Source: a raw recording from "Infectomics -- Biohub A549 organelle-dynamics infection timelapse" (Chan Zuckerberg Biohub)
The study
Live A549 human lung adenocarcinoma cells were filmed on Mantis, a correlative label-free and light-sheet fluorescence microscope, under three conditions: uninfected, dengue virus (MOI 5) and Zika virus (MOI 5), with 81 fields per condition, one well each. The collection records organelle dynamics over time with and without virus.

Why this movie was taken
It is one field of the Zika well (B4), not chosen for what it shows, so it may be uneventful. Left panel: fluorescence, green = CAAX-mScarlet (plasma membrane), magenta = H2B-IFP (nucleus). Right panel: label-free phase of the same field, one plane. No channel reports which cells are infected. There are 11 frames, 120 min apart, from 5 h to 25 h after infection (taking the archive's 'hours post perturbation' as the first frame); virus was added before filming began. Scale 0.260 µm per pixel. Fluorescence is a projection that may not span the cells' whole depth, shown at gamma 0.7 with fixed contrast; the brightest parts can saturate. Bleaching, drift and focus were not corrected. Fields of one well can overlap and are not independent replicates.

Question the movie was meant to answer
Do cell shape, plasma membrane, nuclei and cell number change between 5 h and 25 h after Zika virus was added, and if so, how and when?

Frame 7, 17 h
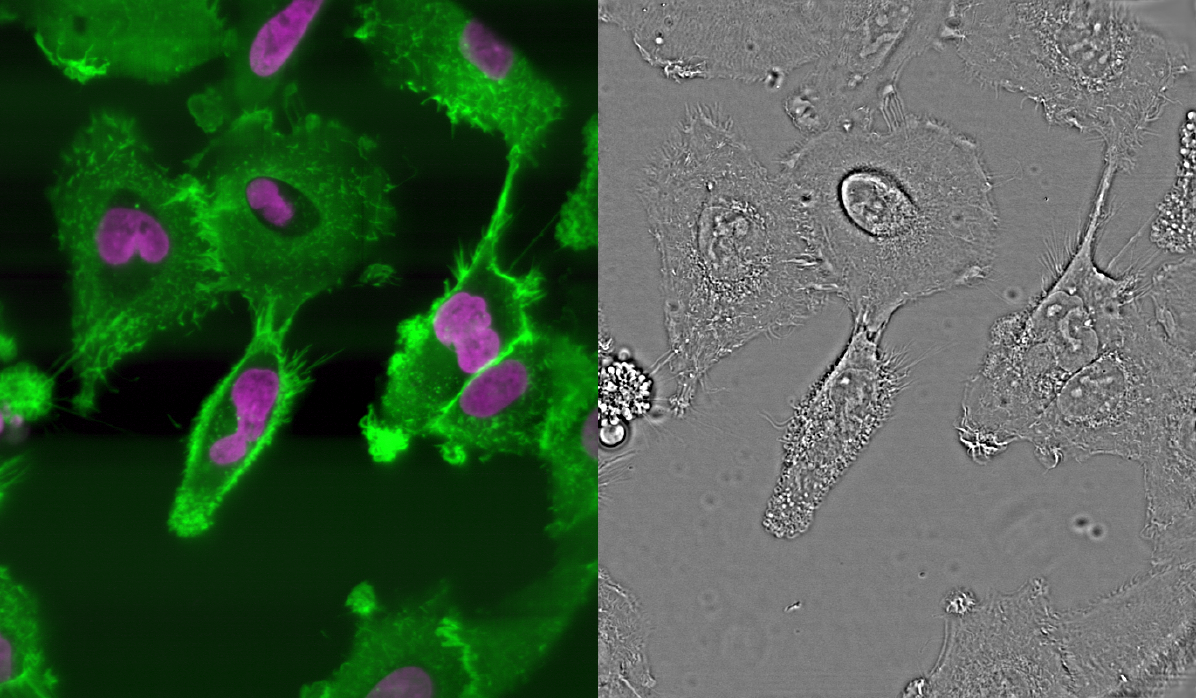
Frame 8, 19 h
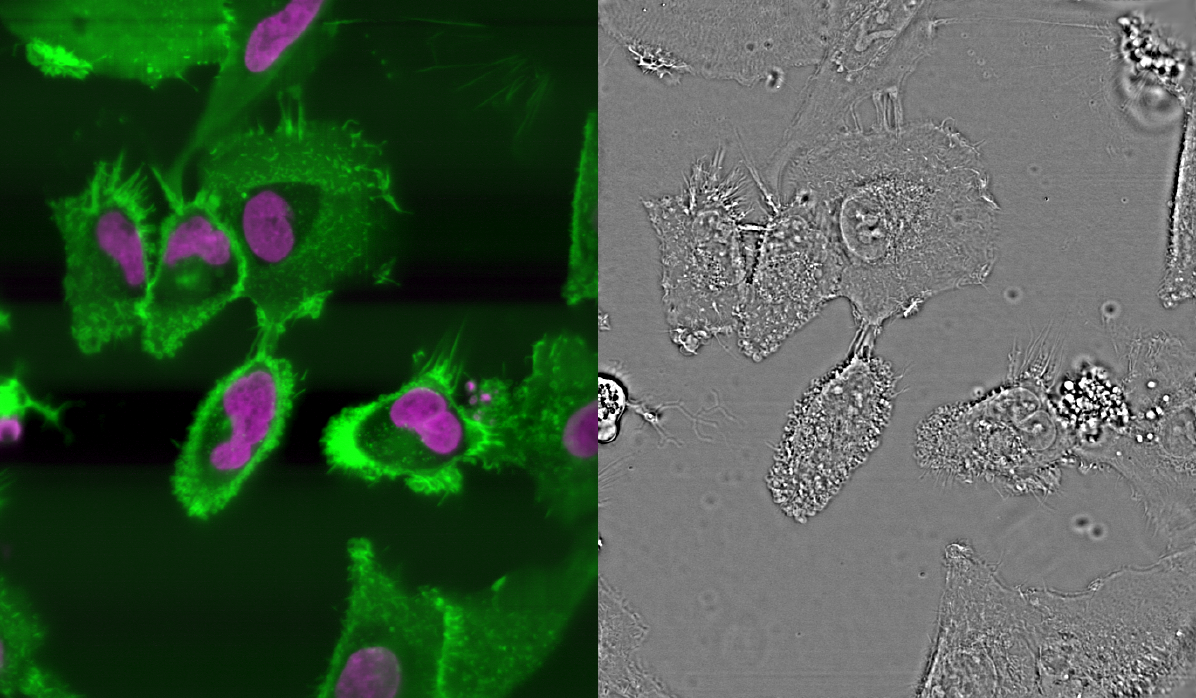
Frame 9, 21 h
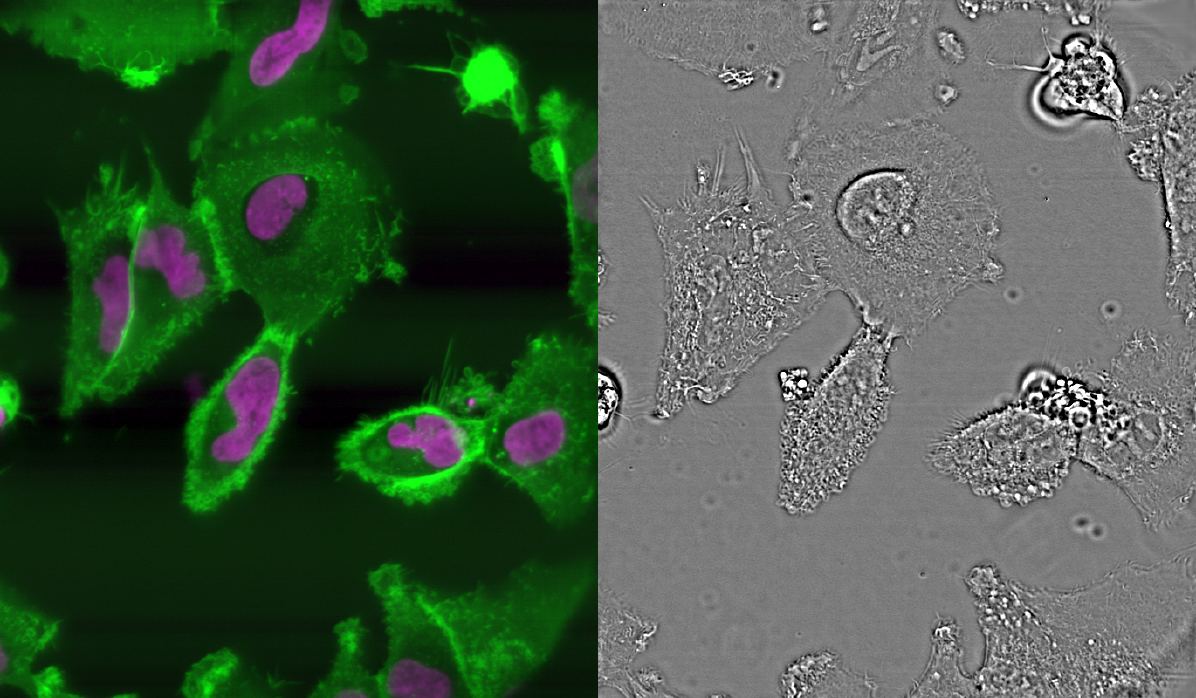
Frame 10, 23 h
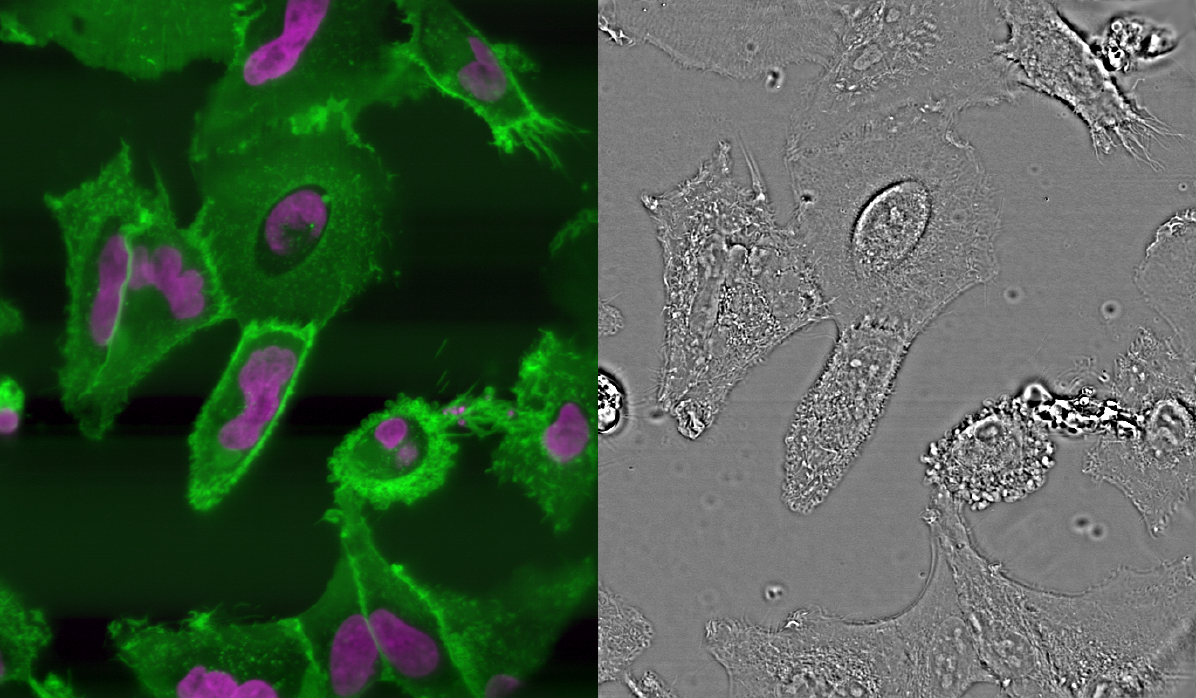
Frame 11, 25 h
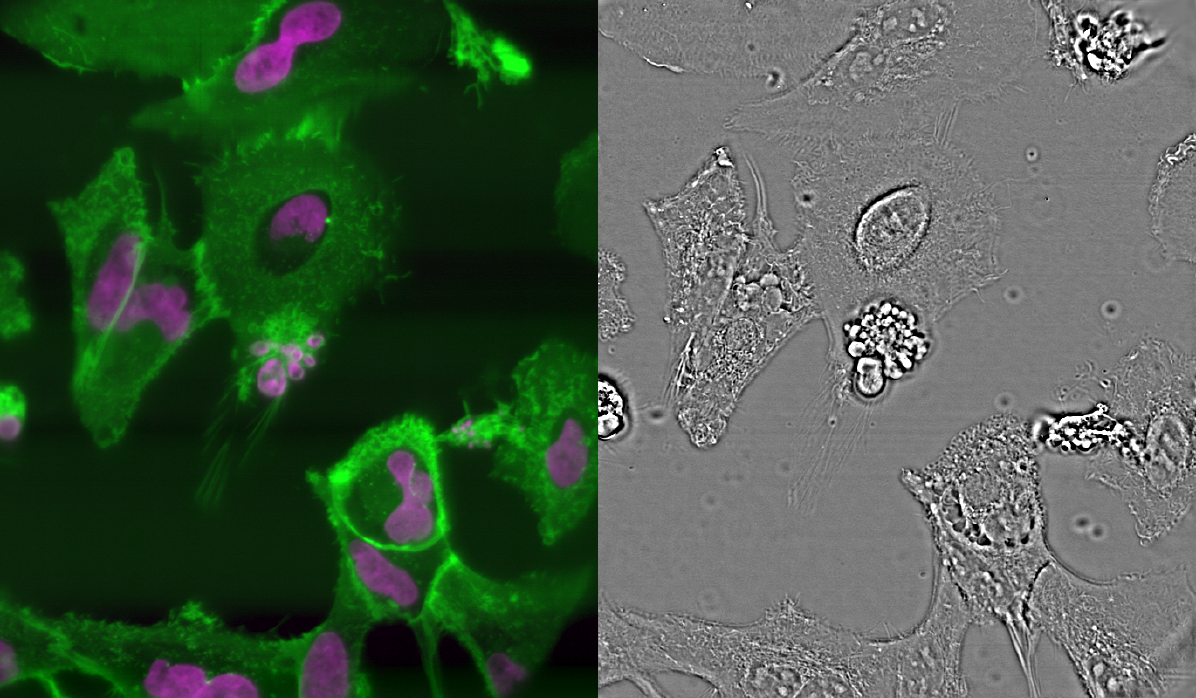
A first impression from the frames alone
Dark crescent-shaped spaces ring the nuclear region of a cell recovering from blebbing. The frames show a rounded, blebbing cell at 23 h. At 25 h a ruffled cell there has dark phase crescents around a multilobed nucleus, inside a strong CAAX ring. From the earlier notes, similar crescents occur in two other fields of the Zika well at 25 h and not in three uninfected fields examined. Zika is known to vacuolate neural progenitors [PMC9555206]. The inference is late cytoplasmic vacuolation. Macropinosomes from the ruffles, or phagosomes holding debris from the neighbour that broke up by 19 h, would look similar. No channel marks infection, and fields of one well are not replicates.

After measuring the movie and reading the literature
Dark pockets ring the nucleus, late Zika well
About a day after Zika virus was added, dark pockets appeared between the cell edge and a compact central body in 7 of roughly 60 cells in three fields of one well, and in none of about 56 cells in two uninfected fields; whether those cells were infected, and what the pockets are, was not tested.

What cannot be tested comes first: nothing marks infection, ER, endosomes or fluid, there is one phase plane and one well per virus, and scoring was by eye and not blind. Cause and mechanism are inference.

The observation holds. Between 23 and 25 h the lobed-nucleus cell passes from blebbing to a ruffled form whose nucleus and a granular body beside it are bordered by dark pockets. The ring is incomplete. The pockets sit 1-6 µm inside the CAAX ridge and outside the H2B signal.

It repeats. Seven Zika-well cells show clear pockets: 1 of about 15 in this field, 5 of about 17-19 in 002005, and 1 of about 25 in 008006; none of about 56 uninfected cells at 25 h did, nor any at earlier frames. One 002005 cell shows none by eye at 19 h and keeps them from 21 to 25 h. These cells are not independent.

Some measurements cut the other way. Dark area within the membrane was 37 µm2 in the target and 46-80 in affected 002005 cells, but texture alone gave about 12 at 19 h, and one uninfected cell scored 40 because the trace took in its external halo. Area alone thus does not separate the target from controls. Position does: rounded controls carry their dark fringe outside the membrane. Two whole-field detectors failed their positive control and say nothing.

Could the display have made this? The fluorescence is a projection and the phase one plane, so a pocket could lie at a different depth from the membrane it appears inside, and in the target the adjoining neighbour could leave a cleft. Phase grey is not absolute: the pockets are darker than blank medium, so fringes may exaggerate them and fluid content is not shown. Neither effect readily gives septate pockets on sides of isolated 002005 cells that face empty substrate. No averaging over time is involved; frames two hours apart hide how pockets form.

The best explanation is late virus-associated vacuolation. The nearest paper opened is the review PMC6971992, describing ER-derived vacuoles and paraptosis-like death in Zika-infected cells from Monel et al., which was not readable here. Zika vacuolation is also reported in neural progenitors and myoblasts, and perinuclear ER compartments in PMC10754076 could explain the granular body. What is left as new is modest: live A549 views that place the pockets between the cell edge and a compact centre. Two dengue-well cells instead showed a fine foam, too few to call a difference between viruses. Macropinosomes and a stressed well remain open. Blind scoring across replicate wells with infection and ER labels would decide.

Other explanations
1. Gaps between overlapping cells. For: a neighbour reached the target's lower rim between 23 and 25 h. Against: pockets lie inside the CAAX arc and also on the right, which faces no cell; the 002005 right cell has them on sides facing empty substrate. No z-stack to decide. About 15% for the target, under 5% for 002005.
2. Macropinosomes. For: ruffling, blebbing cell; A549 can undergo chemically induced methuosis (abstract only). Against: pockets hug the central body; no CAAX rim is seen, though blur could hide one. About 20%.
3. Phagosomes with debris. Against: no H2B-positive body seen within a pocket; the debris remains outside as one cluster. About 5%.
4. Phase halo or reconstruction fringe. For: phase grey is not absolute, and dark fringes accompany bright edges. Against: control halos lie outside the membrane, whereas these are discrete, septate spaces inside it. It may exaggerate their darkness. About 7%.
5. Stress, density or light damage in this well. Uninfected 005005 has a similar nuclear count (17-18) to 002005 (17-19), which weakens density, but its cells look more spread and confluent. One well cannot exclude it. About 20-25%.

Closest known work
Nearest opened: PMC6971992 (review), which summarises Monel et al. 2017: time-lapse and EM showing extensive ER-derived vacuoles and paraptosis-like death in Zika-infected cells, blocked by PI3K/Akt inhibition. Same: virus, late vacuolation, time-lapse. Differs: the cells named for that study are HeLa, fibroblasts and astrocytes; ER origin was shown there, not here.
- Monel et al., PMC5470047: not in the open collection, not read. It may show the same layout.
- PMC9555206 (opened): Zika neural progenitors, vacuoles in EM, increased at 72 h.
- PMC7508361 (opened): Zika myoblasts, vacuolation at 48 h without caspase 3/7 activation.
- PMC7697661 (opened): Zika neural progenitors, vacuoles in EM with apoptosis.
- PMC10754076 (opened): Zika gathers ER into perinuclear compartments; could explain the granular central mass. No surrounding vacuoles in the passages read.
- PMC9431523 (opened): Zika in A549 by impedance; decline and rounding from about 24 h; no vacuoles in the passages read.
- PMC11496782 (opened): label-free live phase, Vero cells with Japanese encephalitis virus; dark perinuclear bodies were convoluted membranes, a caution against reading dark as fluid.
- PMC9267113 (abstract only): chemically induced methuosis in A549.
What is left as new: live label-free A549 views with a membrane marker, placing the pockets between the cell edge and a compact central body.

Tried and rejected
Two whole-field dark-blob detectors ranked halos of rounded cells above the visible dengue foam; their numbers are not used. The per-cell trace detects the dengue foam but mis-traced one uninfected cell (39.7 µm2) and the target at 19-21 h. Not counted: the left cell pair of the main movie, a weak cell in 002005 near (150,420), a possible cell in 008006 at 25 h near (190,330), and dark bodies in 008006 under debris. An earlier reading of the 008006 cell at 21 h as ambiguous was changed after enlarging it.

